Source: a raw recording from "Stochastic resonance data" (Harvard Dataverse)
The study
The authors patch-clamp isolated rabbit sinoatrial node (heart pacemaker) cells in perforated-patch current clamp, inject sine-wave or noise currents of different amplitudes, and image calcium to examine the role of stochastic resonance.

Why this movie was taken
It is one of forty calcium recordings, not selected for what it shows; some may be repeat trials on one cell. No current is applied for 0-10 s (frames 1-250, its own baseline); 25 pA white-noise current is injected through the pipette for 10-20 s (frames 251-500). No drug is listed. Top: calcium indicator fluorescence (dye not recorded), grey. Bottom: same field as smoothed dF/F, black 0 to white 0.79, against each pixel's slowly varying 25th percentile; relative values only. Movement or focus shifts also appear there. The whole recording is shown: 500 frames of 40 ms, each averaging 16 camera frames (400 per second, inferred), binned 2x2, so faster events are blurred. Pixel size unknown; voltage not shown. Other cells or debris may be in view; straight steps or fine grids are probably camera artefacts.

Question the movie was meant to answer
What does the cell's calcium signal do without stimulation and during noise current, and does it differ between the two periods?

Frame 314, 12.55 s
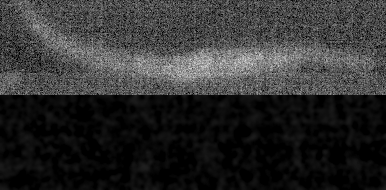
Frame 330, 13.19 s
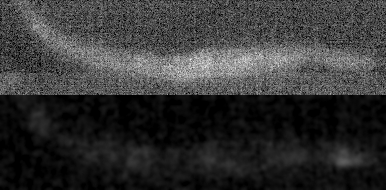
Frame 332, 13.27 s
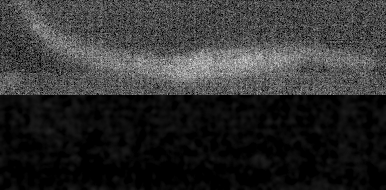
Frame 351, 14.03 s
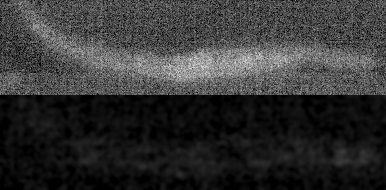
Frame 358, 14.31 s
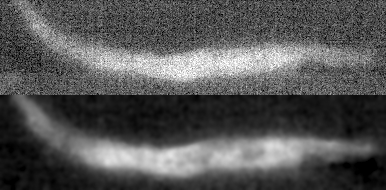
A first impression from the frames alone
Weak, near-simultaneous calcium rises that fail to become beats occur only during noise current. Seen, by the notes' all-frame count: about eight rises spanned nearly the whole cell outside beats during noise (10.62 to 15.99 s) and none in baseline, with no matching bath change. The sheets show strong examples at 13.19, 15.59 and 15.99 s. Baseline bursts such as 0.56 and 8.54 s leave large parts of the cell dark. Established: injected current changes voltage over a whole small cell, and voltage-gated calcium entry can trigger ryanodine receptors. Inference: noise may produce many subthreshold calcium responses for each beat, a signal that beat counting would miss. All eight fall in the first 6 s of noise, so a slow drift in cell state or adaptation to the current is also possible.

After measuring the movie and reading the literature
Noise current brings weak whole-cell calcium rises
In one heart pacemaker cell, ten weak calcium rises spread along most of the cell without becoming beats during 10 seconds of random current, against none above the same size in the 10 seconds before, and a few of them began when a different recorded cell beat.

The deciding tests, alignment with current and voltage, a sham trial and voltage clamp, could not be run. What follows concerns one cell in one recording, with other recordings used for timing.

A slowly firing rabbit pacemaker cell was filmed for 10 s at rest and 10 s with 25 pA noise current. Divided into 12 segments, it gave 10 wide weak calcium rises in noise and none in baseline. The contrast depends on threshold: 11 vs 4 at a lower cut, 4 vs 0 at a higher one, and only about four rises reach 90% of the cell. The noise excess is firm; strict absence before noise is not. The two ends rose together within one 40 ms frame (r 0.90 in the first 6 s of noise), and the bath did not brighten. Frame averaging could hide a fast spread along the cell, but not produce a change at 10 s.

Exclusivity does not carry over: 592 and 606 show wide weak rises without current. In 592, the only other movie with enough quiet time, there were 2 before and 4 during noise.

Is the current responsible? During noise, all six 592 beats fall within 0.1 s of a 606 beat (1.7 expected), but 1 of 4 in baseline. The simplest inference is a replayed noise waveform. With its own beats removed, 611 follows 592 (r 0.34) and 606 (r 0.48) during noise, not before, and no single event carries this. Three of four 592 beats that 611 missed coincide with a weak rise in 611. Counted the other way, the link is thin: 3 of 13 weak onsets near 592 beats, and 6 of 13 near 606 beats, not significant. Recording 610, the same cell at 50 pA (image r 0.985), does not match; 616 does not; 614 matches only with a delay. An event-to-beat distance test was null. Five partners were tried, after inspection, over few independent shifts. I therefore put drive by the current at about 70%. Voltage-gated entry, ryanodine receptors and 'subthreshold' were not tested.

The source paper (PMC13174630, opened) already states that noise increases coupled subthreshold voltage and calcium fluctuations in dormant cells and shifts local releases to larger, more synchronised events, citing Fig 7C-F and S8, which I could not view. The main finding is thus an ordinary instance, in a slow-firing trial, of what the authors report. What remains is the timing agreement between recordings: one moment of current may give a beat in one cell and a failed rise in another. I did not find that in the text read. The deposited traces would settle it.

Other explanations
1. Drift or spontaneous change of cell state at about 10 s (about 15%). For: strongest in the first 6 s; one recording; no sham; most weak rises not individually matched to another cell. Against: timing agreement in noise only, also in the late half.
2. Spontaneous local releases becoming synchronous without following the current (about 12%). For: hot spots; wide weak rises without current in 592 and 606; no match in 610, the same cell. Against: ends together at lag 0, r 0.90.
3. Light, camera, focus or movement (about 3%). For: some cell-bath correlation in both periods. Against: no bath rise at events, survives bath removal, cell-shaped and patchy.
4. Small or failed action potentials rather than subthreshold swings: a variant of the best explanation, not separable without voltage; 15.63 s is the likeliest.
Processing: counts come from the raw panel, not the smoothed dF/F panel, so that panel's baseline did not create them. Each frame averages 16 camera frames and 2x2 pixels and is 8-bit; this can merge local releases within 40 ms into an apparently simultaneous rise, so a fast spread along the cell is not excluded, but it cannot explain a change at 10 s. My detrending and threshold set the count, as the sweep shows. The depositors may have filtered in time. The whole recording was used, with no excerpt or projection.

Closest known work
Nearest: PMC13174630 (opened): same dataset and phenomenon, noise amplifies subthreshold calcium coupled to voltage. Left as new: the same kind of signal in a slow-firing trial, and timing agreement between recordings; neither was found in the text read.
PMC8063038 (opened, passages): dormant guinea-pig cells woken by cAMP signalling; releases grow, synchronise and ignite beats. Differs: drug, not current.
PMC9059386 (opened, passages): review of biological noise and stochastic resonance with subthreshold voltage fluctuations in inferior node cells. Differs: no injected noise with calcium imaging in the passages read.
PMC5834212 (abstract only): identical frozen noise in thalamic neurons; same logic as the timing test, different cell.
PMC9780451 and PMC8997967 (abstracts only): dormant node cells.

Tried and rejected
Bath brightness as cause: rejected. 'Noise only' as a general rule: rejected, 592 and 606 show wide weak rises in baseline, and 611 does at a lower threshold. 'Stops after 6 s': rejected; one wide rise at 17.47 s and narrower ones at 16.91 and 19.92 s. Zero-lag timing match with 610, 614 and 616: none; lag-tolerant match with 614 left open. Event-to-beat distance test: null in all five. One event carrying the result: rejected by leaving each out. Phase reset at noise onset as the cause of shared beat times: unlikely because 592 onsets are irregular (10.58, 12.34, 14.03, 15.55, 18.04, 19.32 s; inference). Searches for an independent report found only the source paper.

